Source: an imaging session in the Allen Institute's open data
# A success lingers into the next trial in upper motor cortex

A mouse that had to earn water by activating a single neuron in its motor cortex failed on most trials, then succeeded 13 times in a row, then mostly failed again. The cells around that neuron carried each success into the next trial. Nine of them were busy when the mouse was resting or failing. They fell quiet as each reward arrived, and took about 13 seconds to recover. The next trial usually began after seven seconds, so it met a circuit that had not yet settled. After a reward, the start of the trial also drew a strong response from a few cells that otherwise answered weakly. The neuron that controlled the water shared this response mainly in the middle of the session, when the mouse did best.

This is one session in one mouse, and the links are correlations. What lingers may be the reward itself, the mouse's movements, or the feel of a spout still beside its mouth.

## The circuit and the task

Layer 2/3 of primary motor cortex combines sensory and other cortical input and passes it to the output neurons of layer 5. Here 26 hand-picked cells were imaged at the top of this layer, 125 micrometres deep, about 19 times a second. The animal was an eight-month-old male whose excitatory neurons made the calcium indicator GCaMP6s. Activity is given as ΔF/F, the rise in fluorescence over baseline, so a value of 1 is a doubling. The recording covers 3.6 minutes of rest and then 18 minutes of task.

At the start of each trial a water spout withdrew, and a tone followed 0.18 seconds later. Whenever one chosen cell, the conditioned neuron, grew brighter than a threshold, the spout stepped toward the mouth. About nine steps within ten seconds brought it into reach, and a lick then released water. This cell's fluorescence alone accounts for the outcome of 76 of the 77 trials with an unbroken signal. The next trial waited until the cell was below threshold. Every pause also held one to three seconds of scheduled blue light, whose target is unrecorded and which drew no clear response.

Other work with this task shows that mice usually improve within tens of trials, and that the conditioned neuron gains more activity than most cells around it (Daie and colleagues, 2026, preprint). This mouse made no lasting gain. It succeeded on 31 of 81 trials: 14 of the first 37, all of the next 13, and 4 of the last 31. Success followed 65% of rewarded trials but only 22% of failures. Outside the long run it followed 44% of rewards, an advantage small enough to be chance.

## Two groups of cells take turns

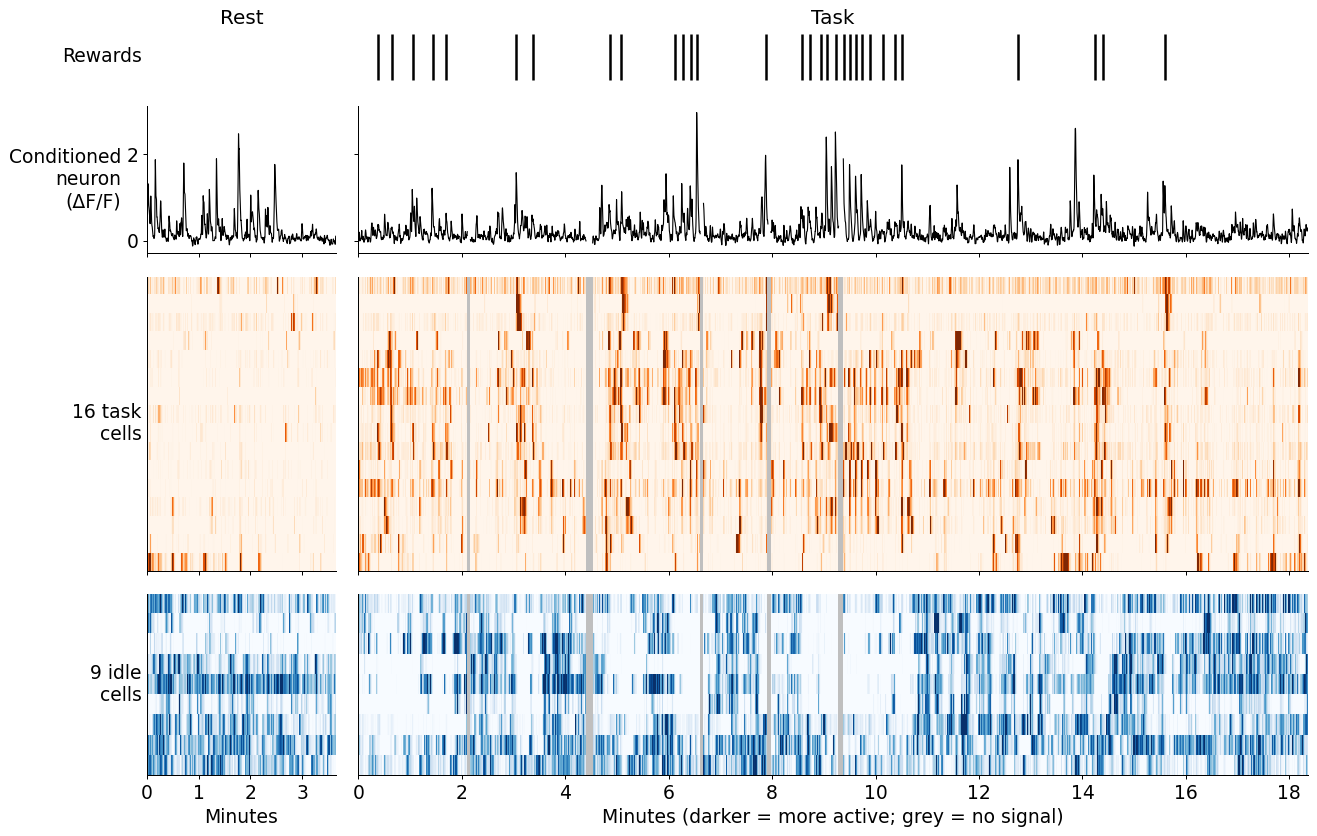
During the task the cells fell into two opposed groups, although three barely leaned either way. Sixteen, here called task cells, were active around rewards, as was the conditioned neuron. Nine, here called idle cells, filled the stretches between. Idle cells averaged 1.8 ΔF/F in failed trials and 0.6 in rewarded ones, counting the pause after each. Task cells did the reverse, at 0.3 and 0.6. The two groups' activity correlated at −0.44, whereas chance alignments never went below −0.16. Of the 26 cells, 25 kept the same allegiance in both halves of the session.

The idle cells were among the most strongly active in the sample. Their calcium signals rose fast and decayed slowly, as signals from spikes do, and reached 2 to 14 ΔF/F depending on the cell. A failed trial was therefore a busy time in this cortex, with a different set of cells at work.

Drinking explains only part of the opposition, which persisted at −0.21 well away from any licking or reward. Movement probably explains a good deal. The brain shifted in depth by about two micrometres either way, a likely sign of body movement. These shifts went with task-cell activity (correlation 0.47) and against idle-cell activity (−0.46). With motion and slow drift discounted, the opposition weakened to −0.19, and with drinking also left out it all but vanished (−0.04). Shifts this small are unlikely to create several-fold changes in brightness. More probably, both the shifts and the cells reflect whether the mouse was active or still.

A similar split is known in layer 5B of motor cortex. There, movement quiets some neurons by reducing their voltage fluctuations, and excites others through a drive that depends on noradrenaline (Schiemann and colleagues, 2015). The same mechanism may operate near the surface, although nothing here tests it.

## Rest resembles failure, except for the conditioned neuron

The groups were defined during the task, so the earlier rest period is an independent test of what they mean. At rest the idle cells averaged about 1.7 ΔF/F, close to their level in failed trials. Task cells were nearly silent, at about 0.2. Eight of the nine idle cells were more active at rest than in rewarded trials, and 15 of the 16 task cells were less active. During a failed trial, the circuit looked much as if there were no task.

Pairs of cells that fluctuated together at rest tended to do so in the task, with a correlation of 0.37 between the two patterns. The opposition between groups, however, was absent at rest, when they correlated at +0.19. That fits an outside signal that pushes them apart when the animal becomes engaged. Mutual suppression through interneurons remains possible, since near-silent task cells would suppress little.

The conditioned neuron was an exception to the silence of the task cells. At rest it produced 3.8 bursts a minute, counting events that at least doubled its fluorescence. That activity would have delivered the spout in 51% of ten-second stretches, against the 35% the mouse achieved in its first 20 trials. In those trials the cell burst only 1.1 times a minute. Even during the winning run it merely regained its resting rate of 3.8. Conditioned neurons are normally chosen for being active, so the resting figure may flatter it.

What the task added was timing. Of the cell's 36 bursts in the task, 16 peaked in the first 1.5 seconds of a trial, a window covering only 11% of the time. Yet success hardly depended on this, because ten seconds is a generous allowance. The same activity, shifted by up to half a minute against the trials, would still have earned about 31 rewards. How much the cell fired mattered more than when.

## The change around a reward outlasts the drinking

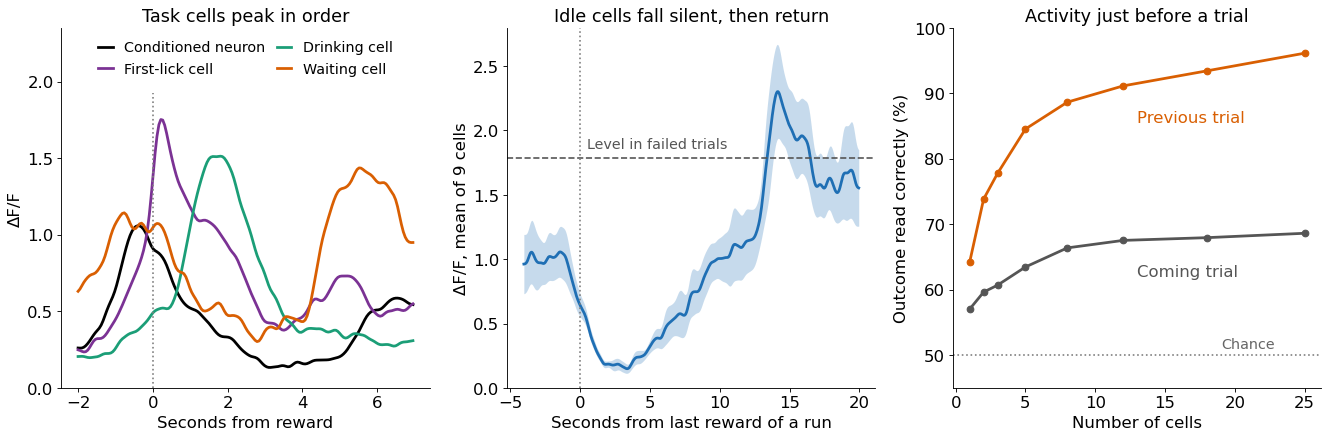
Averaged over rewards, the task cells fired in order. The conditioned neuron peaked 0.4 seconds before the water, as the task requires. Seven other cells peaked between the first lick and 0.6 seconds after it. One of these also fired strongly during the only sustained bout of unrewarded licking, so it probably follows the movement more than the water. A "drinking cell" peaked at 1.8 seconds, about when licking stopped. In all, 15 of the 17 cells outside the idle group had a peak beyond chance. Their average order was nearly identical on alternate rewards (rank correlation 0.95), although single rewards followed it only loosely (about 0.4).

The sequence continued after the drink. Two "waiting cells", which had been active as the spout arrived, subsided and then fired again about 5.5 seconds after the reward. This second peak came before the next tone in 27 of 28 cases. It looks like anticipation, but it did not shift reliably when the next trial came earlier or later. It may simply be the next stage of a routine that follows drinking, such as a change of posture.

The idle cells meanwhile shut down. As a group they fell after all 31 rewards, from 1.0 to 0.2 ΔF/F on average. The end of a failed trial brought only a small dip, from 2.0 to 1.7. The fall began about a second before the water and was nearly half complete when it came, so the approaching spout or the mouse's own action probably starts it. After the 11 rewards that ended a run, average idle activity was lowest at about three seconds, half recovered by ten, and fully back by 13. Single recoveries took from 7 to 38 seconds. The next trial began 5.5 to 10 seconds after a reward, usually inside this recovery.

Reward is known to activate VIP interneurons across the cortex, and these cells release other neurons from inhibition (Szadai and colleagues, 2022). Such a signal could boost the task cells, but would not explain a silence that starts before the water. That more probably reflects sustained arousal or movement, with the spout sitting near the mouth.

## The circuit reports the last trial better than it predicts the next

In the two seconds before a trial began, the mouse was seldom licking, yet its cortex still showed how the previous trial had ended. Idle cells stood at 0.5 ΔF/F after a reward and 1.7 after a failure. The two waiting cells stood at 1.4 and 1.1 after a reward, against 0.5 and 0.3.

The 25 cells other than the conditioned neuron identified the previous outcome with 96% accuracy on held-out trials, where chance is 50%. One randomly chosen cell gave 64%, five gave about 85%, and eight gave 89%. Lingering indicator signal cannot be the whole explanation, because the waiting cells had fallen and risen again by this time. But this need not be a memory. Brain motion alone gave 76%, and after a reward the spout was still at the mouth.

The same activity predicted the coming outcome with only 69% accuracy. Knowing the previous outcome did as well, at 72%. After a failure, the cells gave no warning of which trials would break the losing run: idle activity was 1.7 ΔF/F before both the 11 successes and the further failures. After a reward, it was equally low whether the next trial was won or lost. Runs seem to have begun with something that happened within a trial, perhaps a chance burst, and the altered state came with it.

## The conditioned neuron shares, for a time, a response that follows reward

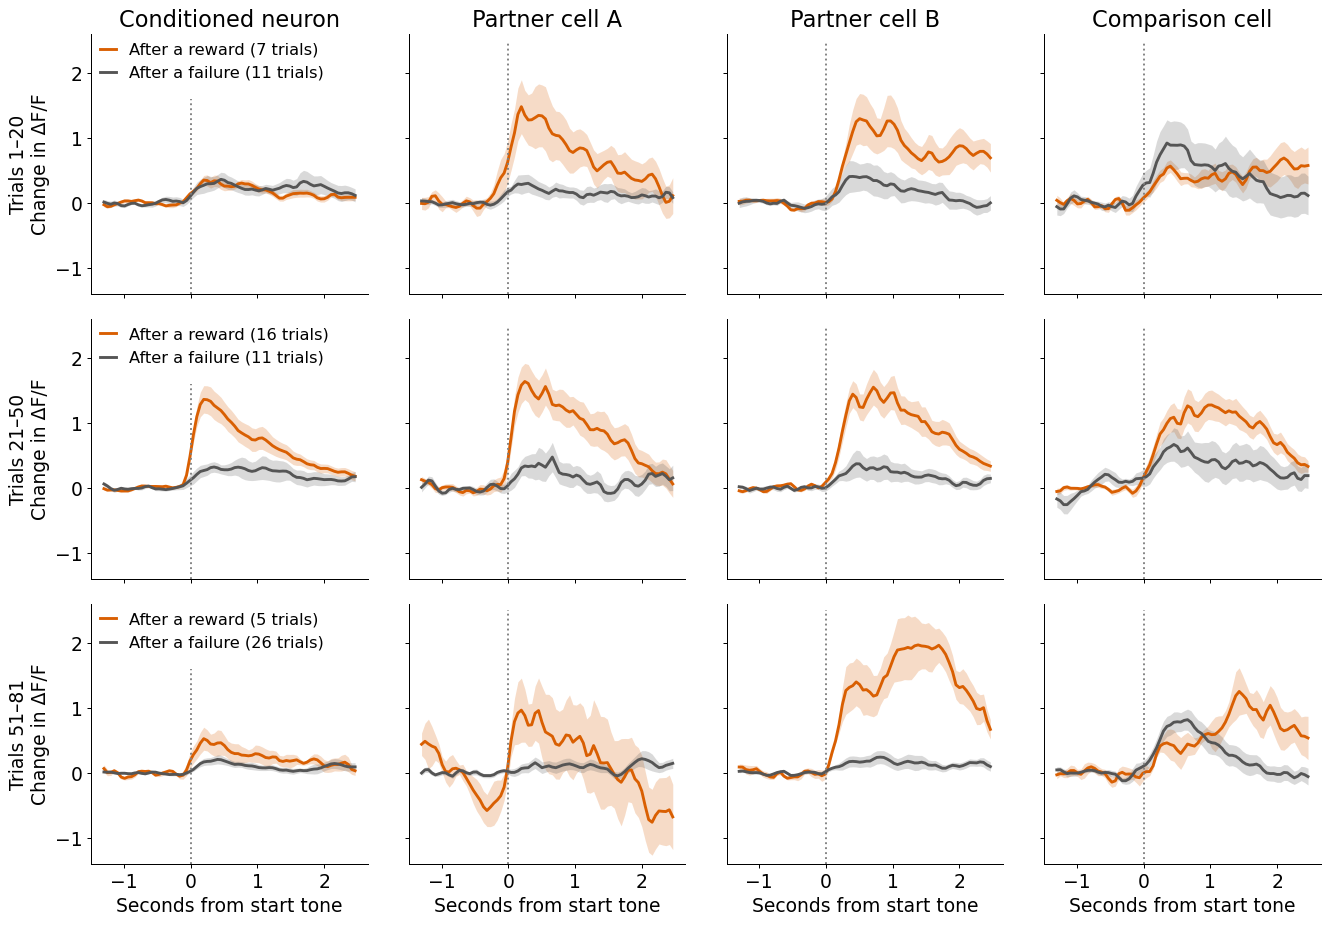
In the first second of a trial, the conditioned neuron rose by 0.75 ΔF/F if the previous trial had been rewarded and by 0.21 if it had failed. Two partner cells, picked for showing the sharpest contrast, gave 1.19 against 0.17 and 1.04 against 0.22. The curves above show means and standard errors. The difference held outside the winning run, where the conditioned neuron gave 0.58 against 0.22. It was also short-lived: one intervening failure removed this cell's advantage.

The whole field did not simply brighten. Most cells responded little in either case, and a comparison cell responded about equally over the whole session, 0.69 against 0.60. News of the trial's start thus reached this cortex after failures too, but recruited fewer cells.

The conditioned neuron and one partner were halfway to their peaks about 0.05 seconds after the tone, and the other partner followed 0.2 seconds later. No licks came this early. So prompt a rise suggests that the trigger was the withdrawal of the spout, just before the tone.

The partners responded strongly after rewards throughout, averaging 1.0 ΔF/F in the first 20 trials, 1.2 in the next 30 and 0.9 in the last 31. The conditioned neuron gave 0.29, then 1.06, then 0.37, while after failures it stayed below 0.3. Its gain was thus confined to trials that followed a reward, and largely faded. The first and last figures rest on only seven and five trials, and the periods were drawn after the fact, so this course is suggestive only.

Learning might have linked the conditioned neuron to a pattern the circuit already produced. Daie and colleagues found that learning reroutes activity toward the cells that drive a conditioned neuron, although their gains came just before reward more than at the trial's start. But here the comparison cell, which did not control the spout, rose and fell in the same way (0.38, 0.96, 0.38). And the conditioned neuron, essentially uncorrelated with the partners at rest, already correlated with them at about 0.3 in the first 20 trials. A passing rise in engagement, shared among cells, fits as well as new connections do.

The response may also be sensory. After a reward the spout withdraws from right beside the mouth, which is a stronger stimulus. The partners stayed weak, at about 0.2, even after near misses that had brought the spout at least two-thirds of the way. But the conditioned neuron's response did grow with the distance the spout had come (rank correlation 0.34 among failures). What looks like a memory of reward could be a reaction to losing a spout that was within reach.

## The same reward has two different aftermaths

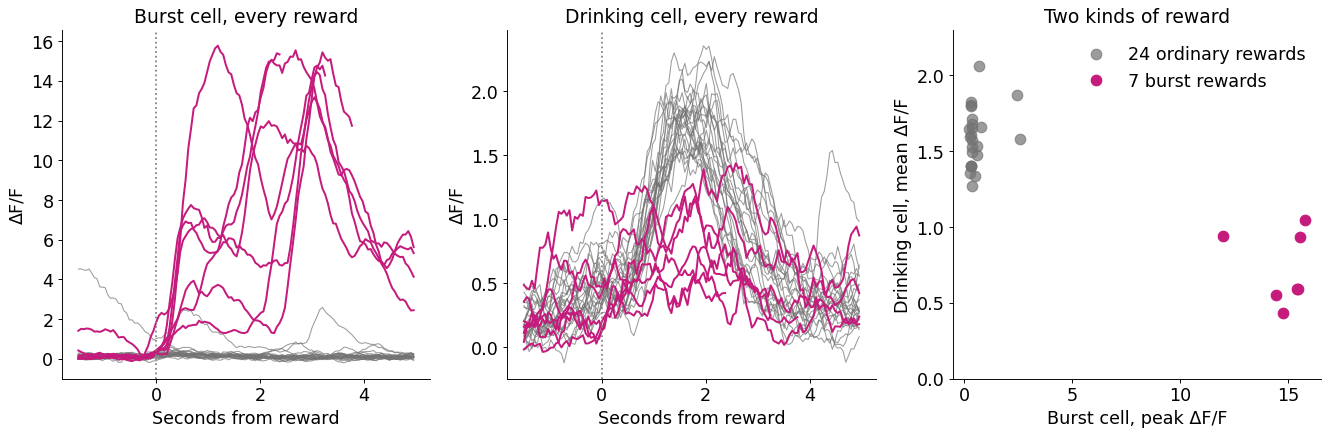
One usually quiet cell behaved in an almost all-or-none way. After seven of the 31 rewards it reached 12 to 16 ΔF/F, a ceiling that may reflect saturation. After the other 24 it never exceeded 2.6, and usually stayed flat. Six of the seven bursts were under way within half a second of the water. They were scattered from 3 to 16 minutes into the task, and mostly followed quick successes, won in a median of 1.4 seconds against 4.0 for the rest.

The drinking cell marked the same seven occasions by responding weakly. It normally gave a very consistent 1.6 ΔF/F between 1 and 2.3 seconds after the water, compared with 0.1 after a failed trial. On the burst rewards it gave 0.7. Its seven weakest responses were exactly those seven, a match that would arise by chance less than once in ten thousand, even allowing for a search through all the cells. The field as a whole did not dim: two other cells rose with the burst, and the typical remaining cell was unchanged.

The mouse began drinking in the same way on both kinds of occasion, with a median of 12 licks in the first 1.5 seconds. But it went on touching the spout for longer on burst rewards, until 2.5 seconds against 1.8. A reasonable guess is that the mouse sometimes added a different action, such as bringing a paw to its mouth, and that the two cells belong to competing movements. Averaged over trials, both would pass for ordinary reward cells, one peaking a second after the other. Single trials show that their full responses never occurred together.

## How the run ended

The conditioned neuron's baseline fluorescence faded by 17% over the task, as did that of the typical task cell, probably through bleaching or slow optical drift. The threshold was lowered twice before the winning run, by about 10% in all, roughly offsetting the fading so far. That help does not explain the run, since 11 of its 13 trials would have succeeded under the original threshold.

Further fading made the last stretch harder. Had the baseline stayed at its level during the run, the same activity would have earned 8 to 12 rewards in the last 31 trials instead of four. Small signals mattered because the threshold lay close to the noise. Without fluctuations faster than half a second, which are probably mostly measurement noise, about a third of the session's successes would have been lost.

But fading did not end the run: a steady baseline would have rescued none of the eight failures that followed it. On the first of them, straight after a reward, the conditioned neuron gave no opening response at all. From the run to the final stretch its bursts fell from 3.8 to 1.6 a minute, and idle activity tripled. Waning thirst or effort may have contributed, yet the mouse collected all four late rewards within about 0.2 seconds of the spout's arrival. On the following trials the partner cells responded at full strength, but the conditioned neuron gave only about half its mid-session response, and just one of the four was won.

One guess is that successes supported each other for a while: the spout's withdrawal excited the conditioned neuron, which brought the spout back. Giving free water before some trials, with the spout's position controlled, would test whether reward plays any part. If reward itself primes the circuit, the idle cells should fall quiet and the conditioned neuron should answer the next trial as though the water had been earned.

